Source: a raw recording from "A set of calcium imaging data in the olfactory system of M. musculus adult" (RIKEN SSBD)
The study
In vivo two-photon GCaMP imaging of the adult mouse olfactory system (sensory neurons, their axon terminals in glomeruli, and mitral/tufted cells), comparing activity during nasal airflow and during odors at several dilutions.

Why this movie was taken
It is one trial of a concentration series that also includes other amyl acetate and ethyl hexanoate dilutions and no-odor blanks. A living, tracheotomized mouse is given amyl acetate 1:100 (inferred from the label 'Aa100') under artificial sniffing, one cycle per 0.6 s (inferred). GCaMP3, brighter when calcium rises, is in mitral/tufted cells of the olfactory bulb, probably dendrites in glomeruli (inferred). Both panels show the same 509 x 24 µm strip. Top: gray fluorescence, lightly smoothed. Bottom: dF/F against the mean of 48-53 s, 4 µm blur: black no change, red +30%, yellow +80%, white +150% or more, blue -25%, cyan -50%. 207 frames, 0.106 s apart, each the mean of 3 scans, cover 48.0-69.8 s of a 73 s recording. Stimulus times are not recorded; onset near 55 s is inferred from sampled trials of the series, and the odor's end is unknown. No motion or bleaching correction; detector offset not subtracted.

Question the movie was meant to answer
Does calcium along the strip change during the odor trial, and if so where, when, in which direction, and with any relation to the sniff cycle?

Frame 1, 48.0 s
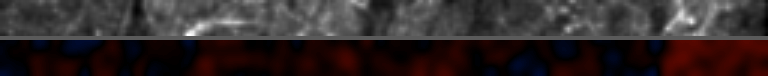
Mitral and tufted cells, the output neurons of the olfactory bulb, are probably seen here through their dendrites in several neighbouring glomeruli. Each glomerulus is known to gather axons from sensory neurons sharing one odorant receptor. Those axons release glutamate onto the tufts, while periglomerular and short-axon cells can hold the tufts back, so an odor can excite some glomeruli and suppress others. Calcium enters active dendrites through voltage-gated channels and NMDA receptors, and GCaMP3 reports it with a decay of a few hundred milliseconds, which should blunt but not necessarily erase a 0.6 s sniff rhythm. Because airflow itself can drive sensory neurons through their mechanosensitivity [PMC8007577], artificial sniffing may pace the cells even without odor. The trial asks which glomeruli amyl acetate recruits or silences.

At this moment, about 7 s before the inferred odor onset, the cells show no strong drive. The neuropil has a mottled resting fluorescence with a few brighter processes, probably thicker or strongly expressing dendrites, and most of it sits close to its mean. One end segment, from a bright process outward, is uniformly raised by about 8%. That coherence suggests one glomerulus with spontaneous or airflow-driven activity, though a small tissue shift could also contribute; one frame cannot tell.

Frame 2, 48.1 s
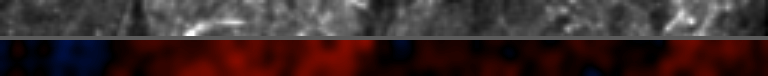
A stretch of neuropil spanning about 150 µm, between two dark gaps in the resting fluorescence, brightens together within one frame, from about 3% to 10% above its mean, while the tissue beyond either gap stays near its mean or slightly below. Mitral and tufted tufts sharing a glomerulus receive common sensory input and are coupled by glutamate spillover and gap junctions, so a shared calcium rise that stops at a gap is what glomerular organization predicts. The width is large for one mouse glomerulus, whose median effective diameter is about 78 µm [PMC12686850], so this may be two or more neighbours.

Odor is not expected yet, so the likely drivers are airflow or spontaneous bursting; one frame cannot show a sniff rhythm. The bright process inside the stretch barely moves sideways, which argues against lateral drift, but a small focus shift remains possible. The end segment raised earlier stays raised. If the two are real, separate glomeruli are fluctuating out of step, and the signal must return before either counts as an event.

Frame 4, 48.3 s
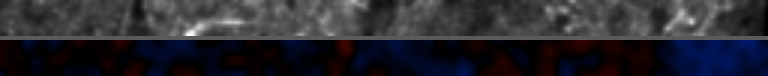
The mitral/tufted neuropil comes down from its shared rise. The roughly 150 µm stretch is still about 7% above its mean at 48.2 s, then falls to about zero within one frame. The end segment around the bright dendrites is already back at its mean by 48.2 s and now sits about 7% below it. Since that mean includes the raised moments, zero is only the middle of a fluctuating signal, and the dip could be its trough rather than inhibition.

The fall is quick but small. GCaMP3 is known to decay over a few hundred milliseconds, for example about 220 ms in beating heart cells [PMC4630588], so a drop of some 8% per 0.1 s in a rhythmically active dendrite does not by itself rule out calcium. The end segment drops about a frame before the stretch, as two separately driven glomeruli might. Small focus shifts from heartbeat or breathing remain an alternative, even though the dendrites hold their lateral positions. Airflow-paced activity becomes likelier if the same segments rise again about every 0.6 s.

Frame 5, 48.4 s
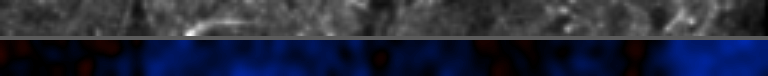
The mitral/tufted neuropil between the two dark gaps goes on dimming, from about zero to roughly 7% below its mean, so its fall lasts at least 0.2 s. The end segment around the bright dendrites, which fell first, sinks further, to about 12% below. Tissue outside the first gap stays near its mean, and the neuropil between the two dimming segments falls only weakly.

The same segments have now risen and fallen within the same borders, the end segment leading by about a frame, which suggests glomerular units clearing calcium between airflow-driven bursts at different sniff phases. Probably no inhibition is needed. Focus shift remains possible, and a rise near 48.6–48.7 s would favour sniff pacing, though artificial-sniff pressure could also move tissue.

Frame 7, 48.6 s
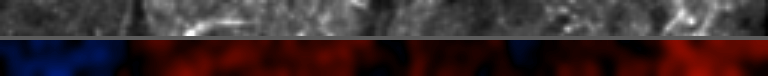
The mitral/tufted dendrites brighten again in the same two segments and the same order, as sniff pacing predicted. The end segment around the bright dendrites recovers first, from about 12% below its mean to near zero at 48.5 s, then to about 12% above. The stretch between the two dark gaps is still low at 48.5 s and climbs to about 8% above a frame later. The end segment was also raised at 48.0 s, so the repeat fits the inferred 0.6 s cycle. Airflow is probably driving sensory input to these glomeruli before odor, at slightly different phases, though one repeat cannot establish a rhythm.

Neuropil beyond the first gap moves the opposite way, sinking to about 5% below its mean. That rules out a uniform brightness change. It may be a glomerulus with another sniff phase, or one held back by periglomerular or short-axon cells. Sniff-locked tissue tilt could also produce opposite changes, although the dendrites keep their positions.

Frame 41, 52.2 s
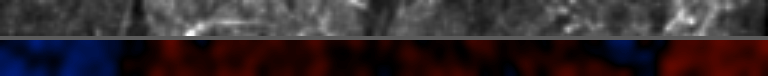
The mitral/tufted dendrites are in the same state as 3.6 s ago, still cycling by roughly 8–12% around their mean in the end segment and the stretch between the gaps, with no added rise or lasting suppression before odor. The interval equals six 0.6 s cycles and returns the strip to nearly the same pattern, which strengthens the case for sniff pacing. The end segment is high at 51.6 s, lowest at 52.0 s and high again now; the stretch between the gaps peaks at about 51.7 s, stays low through 52.1 s and is only now recovering.

Neuropil beyond the first gap, with a smaller swing of about 3–6%, is low at 51.6–51.7 s, reaches or slightly exceeds its mean at 51.8–51.9 s, then sinks again. That weak late peak favours a delayed sniff phase over the steady restraint I suggested earlier. Different receptor inputs and local inhibition could set such timing. The match to the sniff period makes heartbeat an unlikely cause, and the dendrites show no measurable sideways sniff motion, but sniff-locked focus shift would keep the same rhythm and is not excluded.

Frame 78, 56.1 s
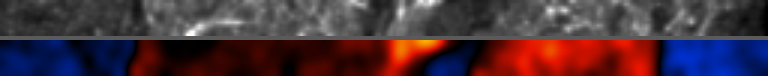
Odor has probably arrived, because the mitral and tufted cells now sort into recruited and suppressed glomerular territories. Neuropil about 120 µm wide, beside the end segment and nearly flat before, gains calcium within about 0.2 s from 55.2 s; its average swings between about 25% and 50% above baseline, and its brightest core reaches about 75%. A narrow neighbour just past the second gap joins later, from about 55.5 s, and peaks near 56.0 s at roughly 40%, with spots near 60%. A wedge between them stays slightly low. Amyl acetate probably drives the receptors feeding both, with a longer delay into the second.

The end segment is now suppressed, cycling from about 15% below its mean to zero, where it once reached +12%. Neuropil beyond the first gap loses about 10%. Reduced sensory input or periglomerular and short-axon inhibition could explain this; in glutamate imaging of other mice, suppressed mitral/tufted cells nearly always received less glutamate [PMC8059884], which favours lost input.

The stretch between the gaps joins weakly: its swing keeps its size and phase, but by 56.0 s it peaks near 20% and its troughs no longer fall below baseline. Odor drive thus seems added to a preserved airflow rhythm. The recruited unit ends this cycle weaker than it began, perhaps adapting. Sharp, opposite changes around stationary dendrites make focus shift unlikely for the large rises.

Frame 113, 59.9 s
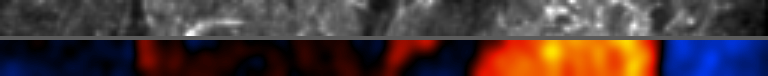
The glomerular units now respond with different time courses: one holds its excitation while its neighbours fade or sink further. The main recruited neuropil still cycles between about 35% and 60% above baseline, almost 5 s after the inferred onset. My suggestion that it was adapting was probably wrong for the whole unit; the weaker moment looks like a sniff trough. Inside it, however, the core eased from its first peak, while the edge beside the end segment climbed from about 35–40% to nearly 60% in the sniff starting near 57.0 s. More than one glomerulus or input may be pooled here. Receptor input is likely being renewed on each sniff, while slow GCaMP3 decay bridges the troughs.

The narrow neighbour past the second gap has fallen from about 40% to 10–15%, with little cycling. Its sensory terminals may be adapting, or local inhibition may be building.

The end segment is suppressed throughout the sniff, at roughly 10–20% below its mean, with its swing about halved, and no longer returns to zero. A growing loss of airflow-driven input would explain this, as would growing periglomerular or short-axon inhibition.

The stretch between the gaps swings from about zero to +20%, still above its pre-odor range, peaking near 59.5 s, thirteen 0.6 s cycles after its 51.7 s peak. Odor has therefore left its sniff timing intact.

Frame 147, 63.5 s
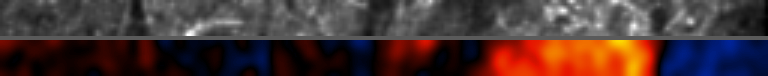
The odor response is partly unwinding: suppression lifts in the outer territories, while the main recruited glomerular unit stays excited but weaker. Neuropil beyond the first gap is released first and abruptly: it stays about 5% low until 60.7 s, then within one sniff resumes its late-phase swing, reaching about +10%, above its earlier range. The end segment follows over about 2 s. By the last two sniffs its dendrites rise from about 15% below baseline at 62.8 s to a few percent above it at 63.0 s, then sink again; they still miss their pre-odor peak of +12%. The inhibition or lost input I thought was growing has therefore mostly relaxed.

The recruited unit now cycles between roughly 28% and 45%, and its narrow neighbour holds at about 10–20%. Its early-sniff rise shows input still arriving, so slow GCaMP3 decay alone cannot explain the persistence. The abrupt release near 60.8 s suggests that odor delivery ended about then, roughly 5 s after it began, with residue still reaching some receptors. Adapting terminals during continued odor, or less lateral inhibition from weaker excitation, could also contribute. The stretch between the gaps sags briefly around 61–62 s, with troughs just below baseline, then regains its full height, peaking near 63.1 s, so airflow drive continues.

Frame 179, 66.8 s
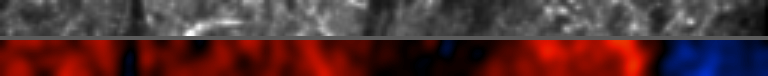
Excitation of the recruited glomerular unit keeps waning, while the territories around it run at or above their pre-odor range. The recruited unit cycles between about 13% and 30%, still rising within the sniff, and its narrow neighbour past the second gap is back near baseline. Fading odor or adapting sensory terminals would both explain this.

The stretch between the gaps swings from about zero to +20%, after topping out near +27% around 64.2 s, and peaks near 66.7 s, 25 cycles after its 51.7 s peak. Its raised level began with the odor response, so it is better read as weak lasting recruitment than as a late rebound. Neuropil beyond the first gap, which odor had suppressed, now goes from about zero to +15%, late in the sniff as before. Its input is probably still airflow-driven, with rebound or release from inhibition adding gain, though slow focus drift could contribute.

The end segment has regained nearly its full swing, from about −15% to +2%, around a level only about 6% below its pre-odor mean. Most of its suppression has relaxed. The remainder is no larger than the slow wander of this segment in a no-odor trial of the same series, so it need not be inhibition.

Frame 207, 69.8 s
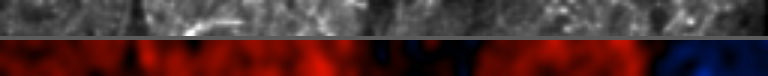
The glomerular network is settling back toward its airflow rhythm but has not fully returned by the movie's end. Mitral/tufted neuropil in the recruited unit now cycles only between about 11% and 25%, still rising with each sniff. A decline spread over many seconds is too slow for GCaMP3 decay alone, so its sensory drive is probably shrinking through odor washout or receptor adaptation. The narrow neighbour stays within a few percent of baseline.

The stretch between the gaps peaks near 69.7 s, 30 cycles after its 51.7 s peak, swinging from about zero to +20%. The end segment still leads it by about a frame, and neuropil beyond the first gap peaks late, near 69.3 s, at about +14%. Amyl acetate therefore changed the gain and mean level of these airflow-driven units while leaving their sniff order intact.

The end segment spans about −14% to +5%, close to its pre-odor range, so its suppression has nearly gone while the recruited unit is still excited. The few percent left could be weak lingering inhibition or reduced input, but slow focus drift would be enough. The raised levels of the stretch and of the neuropil beyond the first gap have not reversed.

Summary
Mitral and tufted dendrites gather in glomeruli, where sensory axons excite them and local interneurons can restrain them. From 48 to 55 s, several units, probably glomeruli, cycle about 3–12% around their means in step with a 0.6 s sniff. The end segment leads, the stretch between the dark gaps follows within about a frame, and neuropil beyond the first gap peaks late.

At 55.2 s, one roughly 120 µm unit gains calcium within about 0.2 s. It swings between about 25% and 60% during the next 5 s (core up to about 80%) and fades to 11–25% by 69.8 s, still cycling. Its narrow neighbour starts about 0.3 s later, peaks near 40% at 56.0 s and is near baseline by 66 s. The stretch between the gaps keeps its swing but rises by about 10% and stays raised. The end segment sinks to 10–20% below its mean by 58–61 s and mostly recovers by 63 s. Neuropil beyond the first gap is suppressed until about 60.8 s, then swings above its earlier range. Amyl acetate probably recruits selected receptor inputs, with reduced input or lateral inhibition suppressing others.

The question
The movie answers most of this clearly. Calcium changes in distinct territories: the recruited unit and its narrow neighbour rise strongly, the stretch between the gaps rises weakly, and the end segment falls (compare 52.2 with 59.9 s). The rise at 55.2 s matches the inferred onset. The sniff relation is strong, with a steady 0.60 s period throughout, although no sniff trace was recorded. A blank trial of the series keeps the rhythm but shows only about 5% slow drift, so the rhythm does not need odor and the large changes do. Percentages may be underestimated, because the detector offset was not subtracted.

The cause is only partly answered. The blank argues against spontaneous drift behind the main changes, but one trial cannot tell lost input from inhibition. Odor offset is undated; the release near 60.8 s suggests about 5 s of odor. Small late offsets, including the end segment's last 5%, lie within drift.

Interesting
1. The recruited unit is not uniform. Its core is strongest at once, while the edge beside the end segment steps from about 35–40% to nearly 60% near 57.0 s. In the amyl acetate 1:900 trial, core and edge move together, the unit's peak is larger (about 75% against 60%) and it ends sooner. Two pooled glomeruli, or a strong odor that saturates or inhibits one input at first, could explain this. The shape is clear, the cause a guess; one trial per dose is thin. Repeats with a photoionization detector, terminal imaging and local GABA-receptor block would test it.

2. Suppression ends before excitation does: abruptly beyond the first gap, over about 2 s in the end segment, while the recruited unit is still well above baseline. If that unit drove the suppression by lateral inhibition, the two should fade together unless inhibition has a threshold. Glutamate imaging elsewhere found that suppressed mitral/tufted cells nearly always receive less glutamate [PMC8059884], so odor may instead reduce airflow-driven input. I am fairly confident in the timing, less in the cause. Terminal or glutamate imaging would decide.

3. Sniff order among airflow-driven units survives, but phase is not wholly fixed. The end segment's lead over the stretch between the gaps grows from about 0.06 to 0.1 s during odor, here and at 1:900 but not in the blank, and the recruited unit comes to peak about 0.1 s ahead of that stretch, having been nearly in step. Odor may advance or shorten some inputs, although scattered light from the recruited unit could pull the end segment's phase. Faster imaging with recorded airflow would test it.

